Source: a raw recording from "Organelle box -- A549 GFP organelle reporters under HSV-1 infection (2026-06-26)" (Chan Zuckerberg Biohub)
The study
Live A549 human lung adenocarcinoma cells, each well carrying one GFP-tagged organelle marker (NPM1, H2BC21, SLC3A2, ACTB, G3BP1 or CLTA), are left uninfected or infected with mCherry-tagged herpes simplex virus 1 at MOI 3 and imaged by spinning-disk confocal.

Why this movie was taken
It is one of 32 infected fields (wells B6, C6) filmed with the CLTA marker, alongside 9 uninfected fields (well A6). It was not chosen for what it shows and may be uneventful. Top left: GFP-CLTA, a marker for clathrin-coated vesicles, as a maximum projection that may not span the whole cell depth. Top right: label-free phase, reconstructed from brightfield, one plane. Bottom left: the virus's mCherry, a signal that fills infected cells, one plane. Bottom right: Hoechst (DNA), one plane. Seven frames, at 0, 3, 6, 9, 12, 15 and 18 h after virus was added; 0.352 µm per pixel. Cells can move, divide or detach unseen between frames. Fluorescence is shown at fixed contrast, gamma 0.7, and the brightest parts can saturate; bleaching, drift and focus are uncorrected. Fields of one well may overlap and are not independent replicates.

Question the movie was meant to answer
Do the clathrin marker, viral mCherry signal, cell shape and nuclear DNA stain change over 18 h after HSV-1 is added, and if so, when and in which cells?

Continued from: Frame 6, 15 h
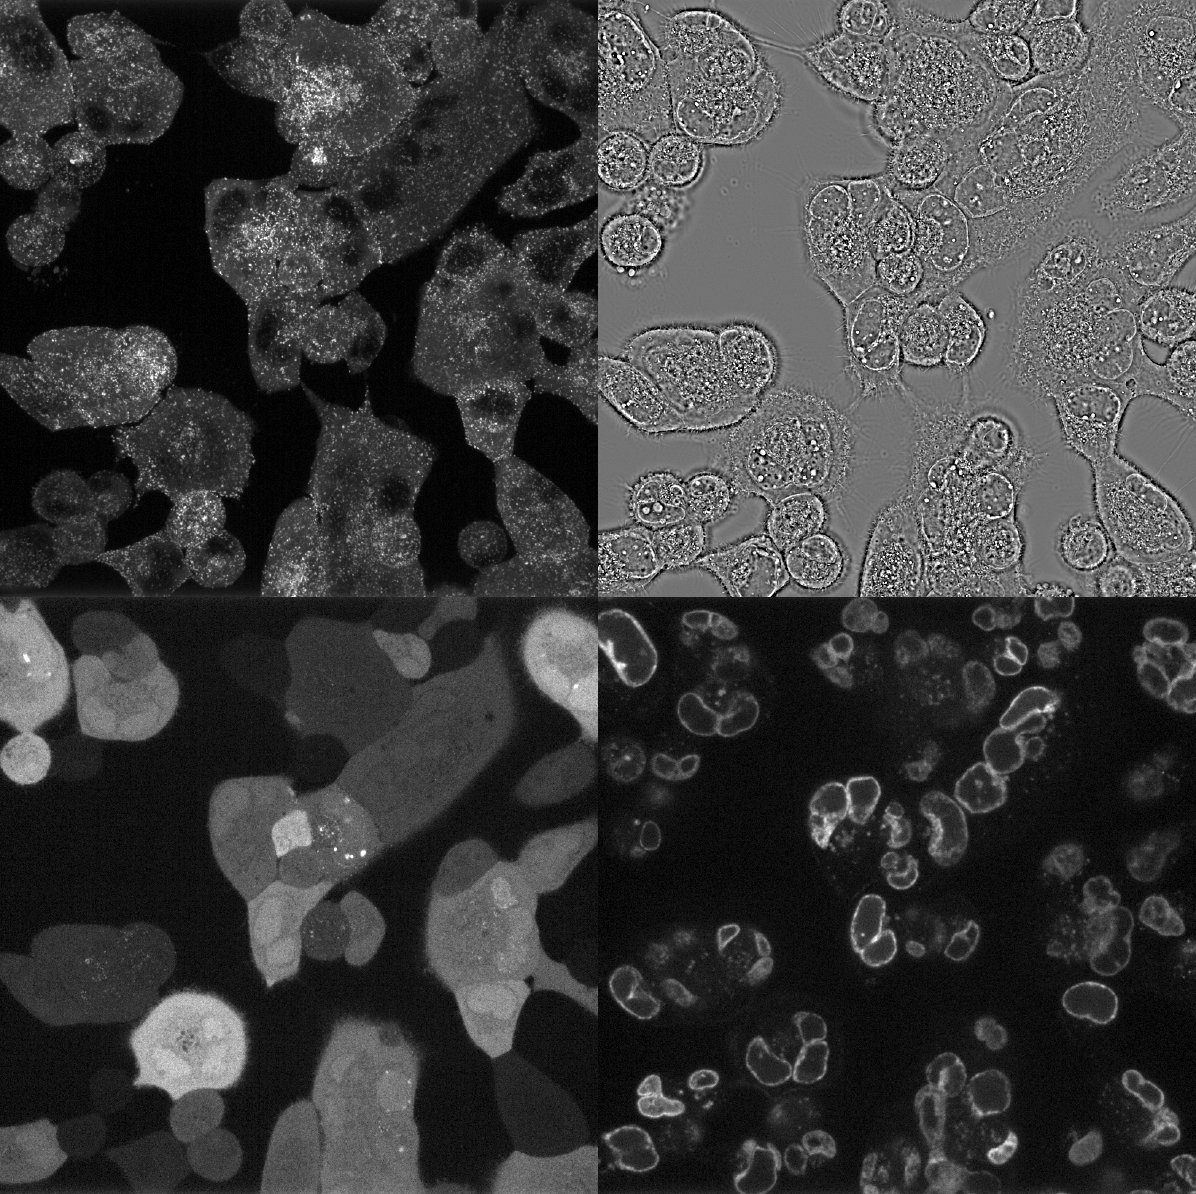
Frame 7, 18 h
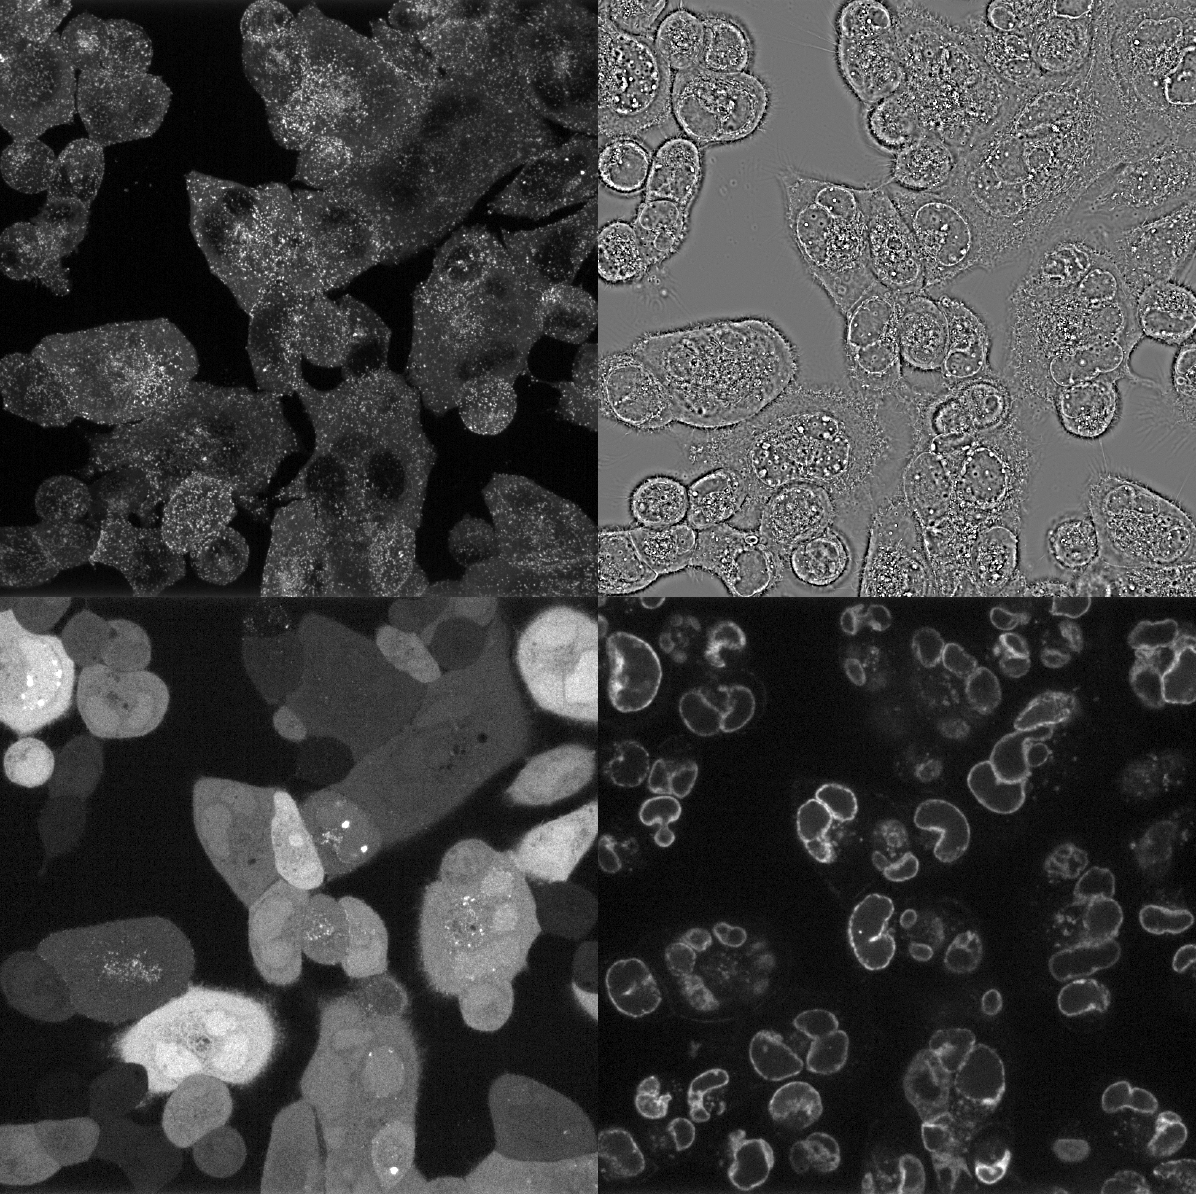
HSV-1-infected cells are still raising expression, and some now collect mCherry into cytoplasmic foci. The two cells at the right margin have gone from dim or moderate to bright, and the dimmer member of the small rounded pair beside the central group has more than doubled, nearly catching its neighbours. In that cell, the large multinucleated cell on the right and the dim large cell on the left, puncta have brightened and clustered near the nuclei. In the latter two they lie near denser GFP-CLTA regions but do not match clathrin puncta spot for spot. Viral protein gathering at Golgi or endosomal membranes is possible; mCherry persisting in lysosomes (PMC3931630) fits too.

The dim large cell on the left is now one smooth-edged body. mCherry is even across the border that separated it from a negative neighbour at 12 h, and several nuclei surround the central foci, as expected of a syncytium formed by fusion.

Chromatin margination advances: about half of in-focus nuclei are hollow, and the kidney-shaped central nucleus is hollower. The compact clathrin patch in the large upper cell has loosened, yet puncta persist.

The small bright cell beneath the large right-hand body has rounded and lost its tether, while the strongest expressor has spread toward its neighbours, the gap below the central group has narrowed and cell-free area has fallen from about 30% to 25%, so contact loss is not one-way. Several cells remain dim at 18 h.

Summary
At 0 h this A549 sheet was nearly confluent, and GFP-CLTA marked scattered vesicles plus dense juxtanuclear clusters, probably Golgi and endosomes. Clefts opened by 3 h and widened by 6 h, when a few cells first showed faint mCherry. At 9 h viral expression was plain, strong in a few cells and faint in more; gaps had grown to about 22% of the field, and about a fifth of in-focus nuclei had DNA confined to a thin rim. From other work, HSV-1 replication compartments fill the nucleus and push host chromatin outward (PMC6832731), which fits these hollow nuclei.

From 12 to 18 h expression rose and recruited dimmer cells, so infection was staggered. Hollow nuclei reached about half of those in focus, mCherry boundaries between several neighbours disappeared, probably by cell fusion, and by 18 h several cells had gathered mCherry into perinuclear foci. Clathrin puncta persisted throughout, so coat assembly probably continued while its membranes were reorganised. Contraction was partly reversible: the strongest expressor contracted at 12 h, then spread again.

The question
The movie, read beside uninfected fields, largely answers yes. Viral mCherry: absent at 0–3 h, barely detectable in a few cells at 6 h, plain in a subset at 9 h, brighter and more widespread at 12–18 h, though some cells stay dim; uninfected fields show none. DNA stain: suspected margination at 6 h, convincing rims at 9 h, roughly half of in-focus nuclei hollow by 18 h; none scored hollow in two uninfected fields. Cell shape: gaps grow from 2% at 0 h to 8% at 6 h, 22% at 9 h and 30% at 12–15 h, while three uninfected fields largely close theirs. Those cultures started sparser, and two other infected fields opened broad gaps only by 9 h, so the small early clefts are less securely viral. The clathrin marker changes modestly: compact clusters fall to roughly half their early number from 9 h onward but stay about as numerous in two uninfected fields. Dense patches remain in some cells, and rounding confounds the projection. Three-hour gaps prevent tracking every cell, and the infected and uninfected fields come from few wells.

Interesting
1. Chromatin margination and reporter level separate. At 15–18 h a dim cell at the left margin has a hollow nucleus. Viral replication may outpace reporter accumulation there, though one optical plane could mislead. Moderately sure; test by staining ICP4, ICP8 and newly made viral DNA in cells of known mCherry level.

2. mCherry foci gather near nuclei, close to denser GFP-CLTA regions in two large cells at 18 h but not coinciding with clathrin puncta. They could be envelopment sites, protein aggregates or lysosomes, where mCherry persists (PMC3931630). Sure of the clustering, unsure of its meaning; test with TGN46, LAMP1 and capsid staining, or correlative electron microscopy.

3. Infected cells probably fuse. On the right (9 to 12 h) and left (12 to 18 h), neighbours with different mCherry levels became single bodies with even mCherry and several nuclei; two of the rounded trio also joined by 12 h. Some HSV-1 mutations make neighbouring cells fuse (PMC5962101), but this strain's fusion behaviour is not given. Lobed and clustered nuclei existed at 0 h, and many adjacent cells keep sharply different levels, so fusion is not general. Moderately sure; test by mixing cells with two membrane or nuclear labels and imaging every few minutes, with and without blocking viral fusion.

